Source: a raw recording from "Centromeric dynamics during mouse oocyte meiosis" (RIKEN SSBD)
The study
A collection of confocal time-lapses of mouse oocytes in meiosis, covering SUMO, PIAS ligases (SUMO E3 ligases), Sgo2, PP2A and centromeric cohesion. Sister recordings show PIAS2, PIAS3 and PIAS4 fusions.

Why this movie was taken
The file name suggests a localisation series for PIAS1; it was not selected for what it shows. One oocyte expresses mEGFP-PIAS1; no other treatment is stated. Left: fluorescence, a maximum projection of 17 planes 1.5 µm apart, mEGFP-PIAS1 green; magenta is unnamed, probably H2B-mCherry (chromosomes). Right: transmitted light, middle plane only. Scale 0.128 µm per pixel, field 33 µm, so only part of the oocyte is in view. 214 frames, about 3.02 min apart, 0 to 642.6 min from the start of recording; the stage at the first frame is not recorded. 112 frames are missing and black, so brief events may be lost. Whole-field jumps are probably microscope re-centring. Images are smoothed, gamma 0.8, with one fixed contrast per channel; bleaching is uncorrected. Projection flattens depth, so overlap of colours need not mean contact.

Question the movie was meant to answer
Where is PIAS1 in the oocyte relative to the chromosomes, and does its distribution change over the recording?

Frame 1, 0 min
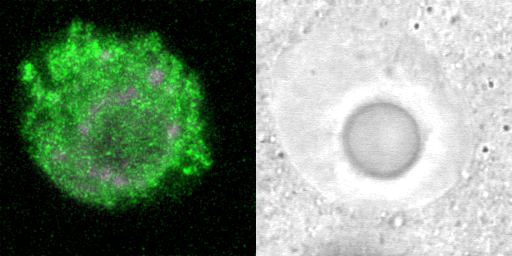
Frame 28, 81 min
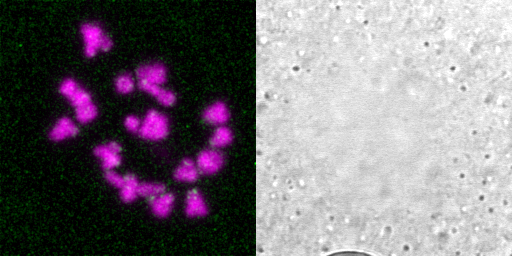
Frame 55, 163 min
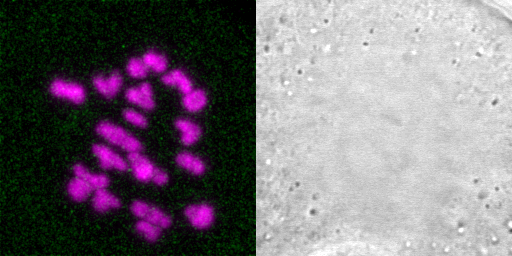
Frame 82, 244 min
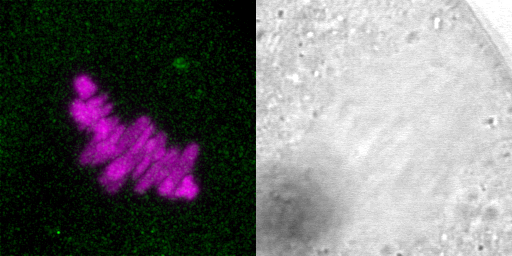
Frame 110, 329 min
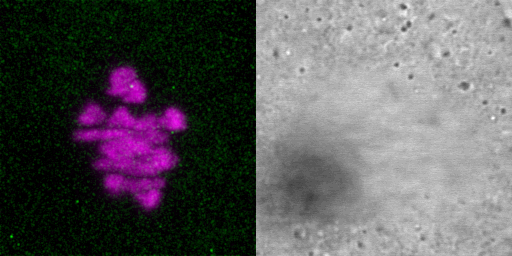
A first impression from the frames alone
An early, brief wave of PIAS1 foci precedes the late one by about six hours. Seen: after nuclear PIAS1 dispersed, small foci appear at chromosome edges, peak at about 75-78 min, persist at 81 min, are sparse at 91 min and largely gone by 97 min. The late foci begin only at about 440-460 min, so chromosomal association is biphasic. Inference: the early wave may coincide with kinetochore or fibrous-corona assembly and end when microtubules attach. It could instead be residual nuclear protein leaving its last binding sites. A first dispersal followed by re-binding favours true recruitment, but the foci are faint.

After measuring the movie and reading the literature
PIAS1 briefly revisits chromosomes early, in some oocytes
In two of four mouse oocytes, a tagged SUMO-attaching enzyme, PIAS1, left the nucleus, returned faintly to spots on the chromosomes for about half an hour, faded, and came back about six hours later; the other two clearly showed only the late return.

Two limits come first. The early pulse is clear in only two of four PIAS1 oocytes, and no centromere marker, endogenous protein or perturbation was available, so its site and cause are untested.

When the oocyte nucleus breaks down, PIAS1 disperses. In the main movie the chromosomal signal falls to 5.1 at 51 min, climbs to 13.6 at 76 min and falls to 2.1 by 112 min. It stays near 1.2 until sustained late recruitment from about 453 min. The rise begins by about 60 min, earlier than first reported. Chromosome area and magenta barely change while integrated green rises 2.5-fold, so here there is net gain, not only the last nuclear protein leaving.

At the peak, foci are about eight times denser on chromatin than off it. Many look close to bivalent tips, where mouse centromeres lie (established knowledge). Statistically this is consistent in L9 but weak in L7, where the peak frame fails. A fainter chromatin-wide signal is also present.

L9 repeats the dip and rise, from 8.4 at 63 min to 20.3 at 90 min, though most frames between are black. L4 does not (maximum 0.32). L2 has no rise (maximum 0.48) but keeps a faint, declining excess of foci, 10.2 against 5.8 off chromatin, which could be residue or a very weak pulse. Adding the scaled L7 signal to their frames gives means of 2.1-5.4, so a full pulse would have been measured. All four show the late wave. Expression or oocyte state may explain the difference; per-movie contrast prevents a firm test, and noise scaling does not rank both positives highest. One PIAS2 movie has no early foci, against high background; PIAS3 could not test the point.

Could processing create it? Maximum projection, smoothing and per-movie contrast can place out-of-plane signal over chromosomes and alter apparent brightness between movies. They do not readily produce a rise and fall within one movie with steady magenta. Black frames limit timing, not existence.

The nearest paper opened is a review describing PIAS3 foci on early mitotic kinetochores, gone by metaphase, and PIASy recruited by RZZ. What remains new is PIAS1, meiosis I, and a pulse separated by about six hours from the late build-up, in two of four oocytes. Termination by stable microtubule attachment is doubtful, because that comes hours later in mouse oocytes (established knowledge). The probable source, Ding et al. 2018, could not be read. This is a modest case of a known kind, weakened by its inconsistency and by use of an exogenous fusion.

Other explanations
(1) Residual nuclear PIAS1 leaving its last sites. For: chromatin-wide residue at the dip in both positive oocytes; L2's faint declining signal fits it. Against in L7/L9: integrated signal rises 2.5-fold in L7 and at least 1.8-fold in L9, where some chromosomes are out of field at 90 min. As sole cause in L7/L9, about 5%. (2) Focus depth, condensation, projection or magenta bleed-through. Against: L7 magenta and mask area stay steady; bright magenta later carries about 1 unit of green; L4/L2 undergo the same chromosome changes without it. L9 is weaker here: its magenta rose from 92 to 114 and its area shrank between 63 and 90 min, but green/magenta still rose from 0.092 to 0.177. About 4%. (3) Dose or oocyte state (exogenous fusion). For: 2 of 4 only; L7/L9 nuclei are brighter on display (110, 114 against 32, 37), but contrast is set per movie. Noise-scaled values 19.7, 22.1, 13.6, 40.4 (L7, L9, L4, L2) do not rank both positives highest; this assumes equal detector settings. As the reason for variability, about 40%; unresolved. (4) Fibrous corona/unattached-kinetochore recruitment ended by microtubule attachment. For: mitotic precedent for PIAS3 and PIASy. Against: L4 lacks it; stable attachment in mouse oocytes comes hours later (established knowledge) while the signal is near gone 35 min after its peak. Recruitment at kinetochores about 30%; ending by stable attachment about 10%. (5) Pulse missed in black frames of L4/L2. Gaps in those windows reach at most about 15 min and the L7 pulse lasts about 30 min; about 5%.

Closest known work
Nearest opened: PMC3474960 (review, passages opened). GFP-PIAS3 forms paired foci at kinetochores in mitotic prophase/prometaphase and disappears at metaphase; RZZ recruits PIASy to kinetochores. Same: early transient PIAS foci. Different: PIAS3/PIASy and mitosis. Left as new: PIAS1, mouse oocyte meiosis I, a dip-rise-fall hours before the late rise, in 2 of 4 oocytes. Others, passages opened: PMC5222697, worm GEI-17/PIAS at the midbivalent after NEBD, not at tips; PMC9913629, SUMO-Aurora B at centromeres in human prometaphase-metaphase; PMC11496499, Aurora B and SUMO-2/3 colocalise in pre-MI mouse oocytes, and the passages read do not follow PIAS1; PMC12436617, cites Ding 2018 for SUMO/PIAS after anaphase I. Ding 2018 not available.

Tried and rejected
Rejected: residue alone in L7/L9; bleed-through and condensation; insensitivity to a full-strength pulse in L4/L2. Not supported: a simple high-expresser account (approximate scaling). Against my reading: L4 and L2 lack the rise; L2 has faint declining foci; L7 tip preference fails in the peak frame; foci are not strictly at edges; the curvature test had no working positive control, since the late plate foci were not flagged as tip-enriched; L4 GV-scaled injections gave only 6-11 foci, so L4 is negative on mean signal more than on focus count. L9's frames around its peak are mostly black (69-90 min), so its peak time and height are uncertain. PIAS2 has high green background (about 35), so its negative is weak. Not possible: centromere marker, endogenous PIAS1, PIAS4, z-planes.

